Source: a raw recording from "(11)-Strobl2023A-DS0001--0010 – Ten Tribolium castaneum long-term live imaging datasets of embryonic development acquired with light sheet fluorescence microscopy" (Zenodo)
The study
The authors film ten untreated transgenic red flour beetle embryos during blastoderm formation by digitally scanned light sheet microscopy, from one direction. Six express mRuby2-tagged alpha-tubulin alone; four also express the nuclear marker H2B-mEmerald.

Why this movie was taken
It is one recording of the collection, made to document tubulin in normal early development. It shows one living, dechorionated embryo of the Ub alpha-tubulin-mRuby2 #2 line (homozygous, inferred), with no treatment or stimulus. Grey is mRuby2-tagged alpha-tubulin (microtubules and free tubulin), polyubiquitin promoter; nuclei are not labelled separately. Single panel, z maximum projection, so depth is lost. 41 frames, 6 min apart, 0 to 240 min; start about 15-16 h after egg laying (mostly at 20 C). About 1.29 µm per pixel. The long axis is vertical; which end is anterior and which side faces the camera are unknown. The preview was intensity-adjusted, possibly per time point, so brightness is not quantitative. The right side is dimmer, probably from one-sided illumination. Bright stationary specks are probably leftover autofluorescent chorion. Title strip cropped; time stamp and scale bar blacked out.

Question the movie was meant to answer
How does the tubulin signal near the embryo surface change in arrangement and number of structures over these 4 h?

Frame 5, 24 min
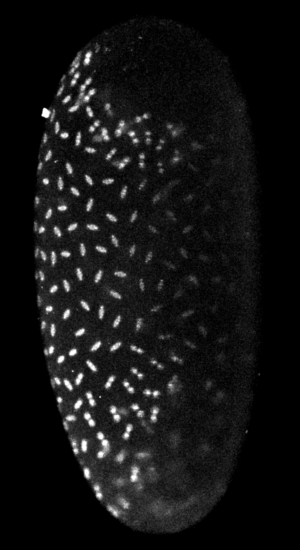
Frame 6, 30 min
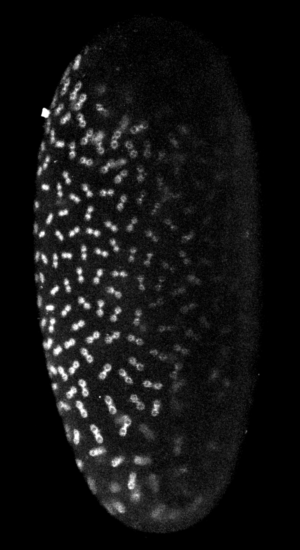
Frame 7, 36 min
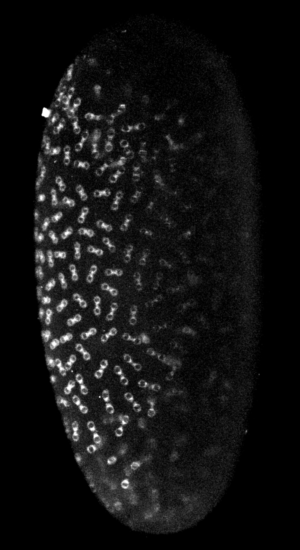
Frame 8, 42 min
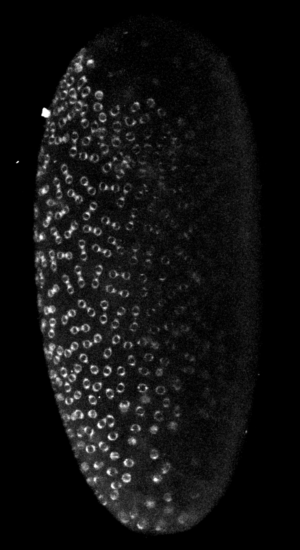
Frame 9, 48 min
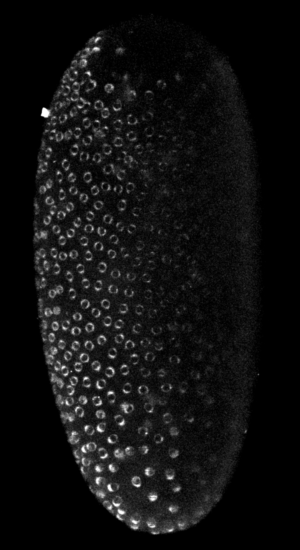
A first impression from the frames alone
Spindles shorten in proportion to energid spacing, although no membranes are resolved between them. Spindles are clearly smaller each round (18, 96 and 198 min). My earlier measurements gave lengths of about 15, 12 and 9 µm, a ratio of 1 : 0.8 : 0.6. Counts in a fixed mid-egg area were about 29, 50 and 85, which implies relative spacing (one over the square root of density) of 1 : 0.76 : 0.58. The near match suggests, as inference, that each spindle is set by its share of cytoplasm or tubulin even in a shared cytoplasm. Spindle scaling is well known where membranes enclose a cell; without them, neighbouring asters or local depletion of components would have to define the territory. A developmental timer that shortens spindles independently of density fits equally well, because only three points exist.

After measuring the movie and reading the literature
Beetle spindles shrink each round; crowding link weak
In 4 of 4 beetle embryos the spindles that separate chromosomes became about a third shorter over three division rounds, but in the first two of those rounds spindles with more room were not clearly longer than crowded ones, and the third round gave no clear answer.

What cannot be shown comes first. No movie here changes nuclear density independently of division round, so cause is untested. Stage was controlled only by shape filters and position, and the third round remains undecided.

The insect blastoderm packs more nuclei onto one egg surface at each division. The first reader saw spindles shrink in step with spacing and suggested that each is sized by its local share of cytoplasm.

The shrinkage is seen in 4 of 4 embryos. In the main movie median length falls from 13.4 to 11.4 to 8.6 µm, and the other three end at 0.64-0.71 of their first-round length. The step-for-step match is not: spacing roughly halves, length falls by 29-36%, and spindles fill a larger share of the gap in 4 of 4.

If local share set length, roomier spindles should be longer within a round. In rounds 1 and 2 combined slopes are -0.08±0.12 and 0.17±0.11, against 1 for proportional scaling. None of the 8 embryo-rounds is positive under base criteria, and slope 1 lies outside the interval in 8 of 8. Against this, DS0004 round 1 becomes positive (about 0.4-0.5) under three of five selections, and the milder slope of about 0.6 is excluded clearly in only 3 of 8 taken singly. Simulated spindles confirm that slope 1 would be seen, but with errors near ±0.2. Between embryos the relation is reversed, though four embryos cannot establish that.

Round 3 speaks partly for the first reader. A joint model gives 0.76±0.14, or 0.34±0.19 without DS0003; estimates allowing embryos to differ run 0.24-0.59. DS0003 is positive under every selection, but some of its fits sit on chorion debris, and I did not rerun it with debris masked. DS0004 shows none.

Could processing have produced this? The movies are intensity-adjusted maximum projections. Blur and saturation barely alter the shortening. Tilt into the egg is invisible, but would have to reach about 45-50 degrees, and widths shrink too. Processing could more easily distort the small within-round slopes.

The best reading, about 60%, is that length steps down with the round or an egg-wide change, while spacing falls separately. A timer and a shared pool cannot be told apart. Nor do the movies show an open cytoplasm: only tubulin is labelled, and Drosophila syncytial spindles have furrows around them.

The passages read of the source paper, PMC10602009, contain no spindle measurement. The nearest opened study, PMC13197460, measures Drosophila syncytial spindles for heat sensitivity. What is left as new is a modest negative test in two of three rounds, in four embryos.

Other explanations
1. Local share of cytoplasm sets length in all rounds (first reader). For: both fall together across rounds; round 3 slope in DS0003; DS0004 round 1 under three selections. Against: rounds 1-2 combined slopes near zero, length falls less than spacing in 4 of 4. About 10%.
2. A weak local effect, mainly at the highest density (round 3). For: joint round 3 slope 0.76±0.14; DS0001 0.43±0.27 base, 0.51±0.24 and 0.53±0.21 under two selections; DS0003 positive under every selection (0.58 to 1.53). Against: DS0004 -0.09 to 0.02; main 0.51±0.36 base but -0.05 and -0.03 under two selections; sparse third in main round 3 has shorter spindles (0.79 of crowded third, no position correction). An overlay shows some DS0003 fits on chorion debris; the test with chorion masked was not run. About 25%.
3. Well-mixed egg-wide depletion. Predicts no local dependence, so it is a form of the best explanation and cannot be separated from a timer here.
4. Artefact as cause of the shortening: about 5%. Maximum projection hides tilt into the egg; a pure tilt explanation would need spindles lying about 45-50 degrees out of the surface by round 3, while widths also fall (about 5.4-7.0 to 3.9-4.5 µm). Blur and saturation do not explain it.
5. Mitotic stage along the waves. Matched spindles change -7 to +3% between consecutive frames, too little for a 29-36% fall, but stage can create or hide within-round slopes: main round 3 went from -0.84±0.23 raw to 0.51±0.36 with covariates. Position is only a proxy for stage; a strict stage-matched slope was not run.

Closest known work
Nearest opened: PMC13197460 (passages). Drosophila syncytial embryos; metaphase spindle length against actin-cap size at 25 and 29 °C. Same: syncytial insect, spindle length, crowding considered. Differs: concerns temperature and failed divisions; the passages show no length-against-spacing test across rounds. Left as new: within-round slopes across three rounds in 4 Tribolium embryos.
PMC8774166 (passages opened), review: spindle length scales with cell size during cleavage. Same: shortening over divisions. Differs: mostly membrane-bounded cells and extract droplets.
PMC9671068 (passages opened): ER disruption shortens Drosophila syncytial spindles. Same: syncytial spindle size. Differs: not density.
PMC8641897 (passages opened): Drosophila internuclear distance falls each cycle and mitotic furrows surround spindles. No spindle length test in passages read.
PMC9259616 (passages opened): cricket cycle length and nuclear speed covary with local density. Spindle length not tested in passages read.
PMC10911390 (opened): no match for spindle length terms.
PMC6047830 (passages opened): Tribolium, nothing on spindles.
Not opened, abstracts only: PMC13448692 (C. elegans spindle length scales with cell size), PMC3576809 (Xenopus kif2a and importin alpha).
Ten searches of open papers found no Tribolium spindle-scaling measurement; this does not exclude one.

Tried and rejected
A check slopes (for example 1.29 in main frame 5, in favour of local scaling) were set aside: neighbour distances were implausibly short, which I infer to be spindles split into two peaks at anaphase or at the rim. With round-matched detection, a neighbour filter and a narrower strip they vanished.
Voronoi spacing with covariates agreed with 6-neighbour distance, except DS0001 round 1 (-1.50±0.44), opposite in sign to local scaling. In DS0003 round 3 Voronoi also gave a positive slope (1.97±0.37).
Repeatability of single spindle lengths across frames is low: r 0.27-0.62 in rounds 2-3, and -0.40 in round 1 from only 4 matches. Random length error does not bias the slopes but widens them.
A check gave no output and was redone smaller.
Not run: chorion masking in DS0003, strict stage matching, simulation at slope 0.6, the four two-colour embryos (not offered), z-stacks. The density-perturbation test is impossible here.
Pixel scale was taken as 1.29 µm in all movies; length over spacing is independent of it.

